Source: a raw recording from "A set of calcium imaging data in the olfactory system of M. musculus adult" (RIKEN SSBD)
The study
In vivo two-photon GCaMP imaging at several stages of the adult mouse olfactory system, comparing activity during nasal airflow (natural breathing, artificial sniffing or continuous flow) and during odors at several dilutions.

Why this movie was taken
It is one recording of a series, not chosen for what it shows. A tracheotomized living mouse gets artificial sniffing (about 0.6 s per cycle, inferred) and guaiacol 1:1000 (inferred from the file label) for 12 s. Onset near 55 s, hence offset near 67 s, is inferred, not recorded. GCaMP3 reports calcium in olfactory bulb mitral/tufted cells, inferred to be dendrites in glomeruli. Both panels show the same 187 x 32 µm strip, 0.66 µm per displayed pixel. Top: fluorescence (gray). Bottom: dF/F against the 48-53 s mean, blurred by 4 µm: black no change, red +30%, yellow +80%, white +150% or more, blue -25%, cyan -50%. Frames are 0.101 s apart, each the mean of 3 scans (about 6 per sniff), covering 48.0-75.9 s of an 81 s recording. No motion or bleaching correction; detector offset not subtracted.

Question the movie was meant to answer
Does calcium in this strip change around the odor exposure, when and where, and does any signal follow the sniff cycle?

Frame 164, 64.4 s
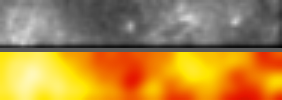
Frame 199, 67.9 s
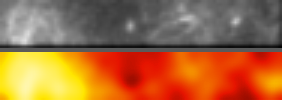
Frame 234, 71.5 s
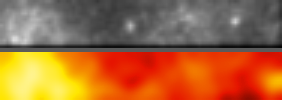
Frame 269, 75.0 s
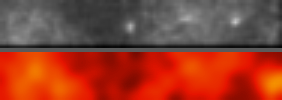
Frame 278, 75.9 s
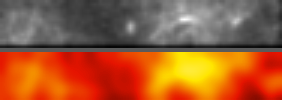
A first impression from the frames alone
Calcium rebounds in two glomeruli about 12 s after response onset, briefly in one and lastingly in the other. Both tuft groups had been sinking over several sniffs. Near 67.6 s the far end turned up within about 0.3 s, to a peak near +130% by 69.2 s. The first glomerulus's pulses grew over the next sniffs, from core peaks near +66% to about +92%, and stayed large to the end. Bleaching cannot produce a rise. The delay matches the inferred 12 s exposure, so odor removal is a likely trigger. Relief from presynaptic or lateral inhibition, or from sensory-neuron desensitization while residual odor still drives each sniff, would fit. Off responses are known, so the unusual part is the joint upturn followed by different persistence. The notes report the same rebound in all four trials.

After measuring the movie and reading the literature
Two smell-map units brighten again after odor ends
In a mouse given a 12-second smell, two neighboring relay units in the brain's smell center grew active again in 4 of 4 repeats about 12 seconds after their response began, probably because the smell was switched off: one surged for a few sniffs and faded, and the other followed about one sniff later with stronger pulses that lasted at least several sniffs.

What is missing comes first: no stimulus trace, second exposure length, blank or sensory-axon recording exists here. The rebound is seen; odor removal as its cause is inferred, and the mechanism is untested.

Both glomeruli respond to guaiacol in their own way. The first switches on within a sniff and pulses strongly; the far one climbs over 2-3 s and pulses weakly. Both then sink, and about twelve seconds after onset both turn up again, in 4 of 4 trials of this field. In the main movie the far end's cycle mean goes from 86% to 116% in two cycles, largely because the dip between sniffs fills in (71-77% to 111%). The first glomerulus's core peaks go from 62-72% to 86-89%. A sliding upturn test reaches 23-40 (far) and 13-18 (first) across trials, and at most 6 during the earlier decline.

Onset varies from 55.05 to 55.85 s, yet the far end departs about 12.1 s later each time, on the 21st sniff. A 12 s exposure gated by sniffing predicts this. So would a process timed from onset; one duration cannot separate them.

"Joint" needs refining. By a scale-free criterion the far end leads by about 0.6 s, one sniff, in 4 of 4; a 3-SD criterion gives 0.12-0.70 s, so the order is firmer than its size. Since the far end moves first, release from lateral inhibition by the first glomerulus is a poor account. "Lastingly" holds in 2 of 4: first-glomerulus peaks exceed their earlier level at the end in 28 and 29, but not in 27 and 30. The far end is below its earlier level in all four.

Some measurements count against a clean story. The first glomerulus's early rise is small, may include light from the far end, and is clear mainly against a falling trend. Profile brightness changes slightly, and the right edge rises by a few percent in three trials. None explains raised pulses at c24-26 in all four trials. Frame averaging, blur and normalization cannot create the turn.

Relief from sensory-neuron adaptation or block, or from local glomerular inhibition, would fit, with residual odor driving sniffs. A transient at valve closing is the main rival. The nearest paper opened, PMC3578271, shows duration-locked OFF responses in juxtaglomerular cells; PMC4585128 shows depression after long odor. What remains new is the sequential rebound of two odor-excited mitral/tufted regions, in one field. The probable source paper could not be read. Varying exposure length while imaging sensory axons would decide.

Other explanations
1) Flow or pressure transient or odor puff at valve closing (about 0.12): fits the brief far-end surge and the 12 s timing. Against: first-glomerulus enhancement builds over several sniffs and peaks stay raised at c24-26 in 4 of 4; baseline sniff-only modulation is only 3-6% in gray-panel units. Not excluded without a stimulus trace.
2) Process timed from onset (about 0.06): not excluded by these data; requires coincidence with the stated 12 s exposure.
3) Focus, motion, bleaching or display artefact (about 0.02): bleaching cannot raise signal. The two regions rise one after the other, and opposite late changes appear in 28 and 29. A small focus contribution is not excluded (profile height changed by 4-8%).
4) Light spread: the early c22 rise falls smoothly from the far end (19-35%) across the gap to 3-9% in the first glomerulus, so part of its first rise may be spread. By c25 the first glomerulus is a separate maximum in 27, 28 (10-15% above c20), with the far end near zero; in 29 and 30 the far end is also still raised. Spread cannot explain the later enhancement.

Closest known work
Nearest opened: PMC3578271 (by keyword): OFF responses in mouse juxtaglomerular neurons, with latency following stimulus duration in three durations. Same: calcium rise at odor offset around glomeruli in vivo. Differs: single juxtaglomerular OFF cells. Left as new: two ON-responding mitral/tufted tuft regions that rebound in sequence, one sniff apart, with different time courses (4 of 4 repeats, one field).
PMC4585128 (by keyword): mitral/tufted glomerular GCaMP2 responses habituate after 30 s odor, attributed to the periphery. Same: depression under long odor. Differs: later test pulses still reduced at 1-2 min; passages read show no offset rebound.
PMC11908152 (abstract; offset terms gave no match): monotonic and non-monotonic concentration responses in mitral/tufted glomeruli, modeled with intra- and interglomerular inhibition. Compatible with larger output on less odor. Differs: no offset event found.
PMC6597857 (abstract only): inhalation-linked dynamics by cell type under artificial inhalation.
PMC8578712, PMC4219419, PMC8127944 (by keyword): no offset rebound in passages read.
Recalled, not retrieved: mitral-cell odor "afterimage" work (Patterson, Lagier and Carleton 2013), a lead only.

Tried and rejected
Rejected as full explanations: duplicate frames and saturation; lateral shift and focus, though a small focus part remains possible; shared illumination change, by difference maps and column profiles; chance fluctuation, by the sliding upturn statistic.
Could the processing make it? Averaging three scans (0.1 s) limits timing to about 0.1 s but cannot create a rise over 1 s. The 4 µm blur could mix borders, but the gray panel, without that blur, gives the same order and delays. dF/F without offset subtraction and the gray panel's black level change percentages, not the turn. The 48-75.9 s excerpt cuts off recovery, so persistence beyond 76 s is unknown. The single plane leaves deeper or shallower tufts unseen.
Measurements against the reading: 3-SD lead only 0.12 s in trial 28; persistence fails in 27 and 30; against a flat reference instead of a falling trend, the first glomerulus never passes 3 SD continuously in trial 27, and later (13.3 s) in 28 and 29, so its early change is clear mainly relative to the decline. The right edge also shows a slight rise in 28-30 (z up to 11 in 29, about 2-4% dF/F), so it is not a clean control.

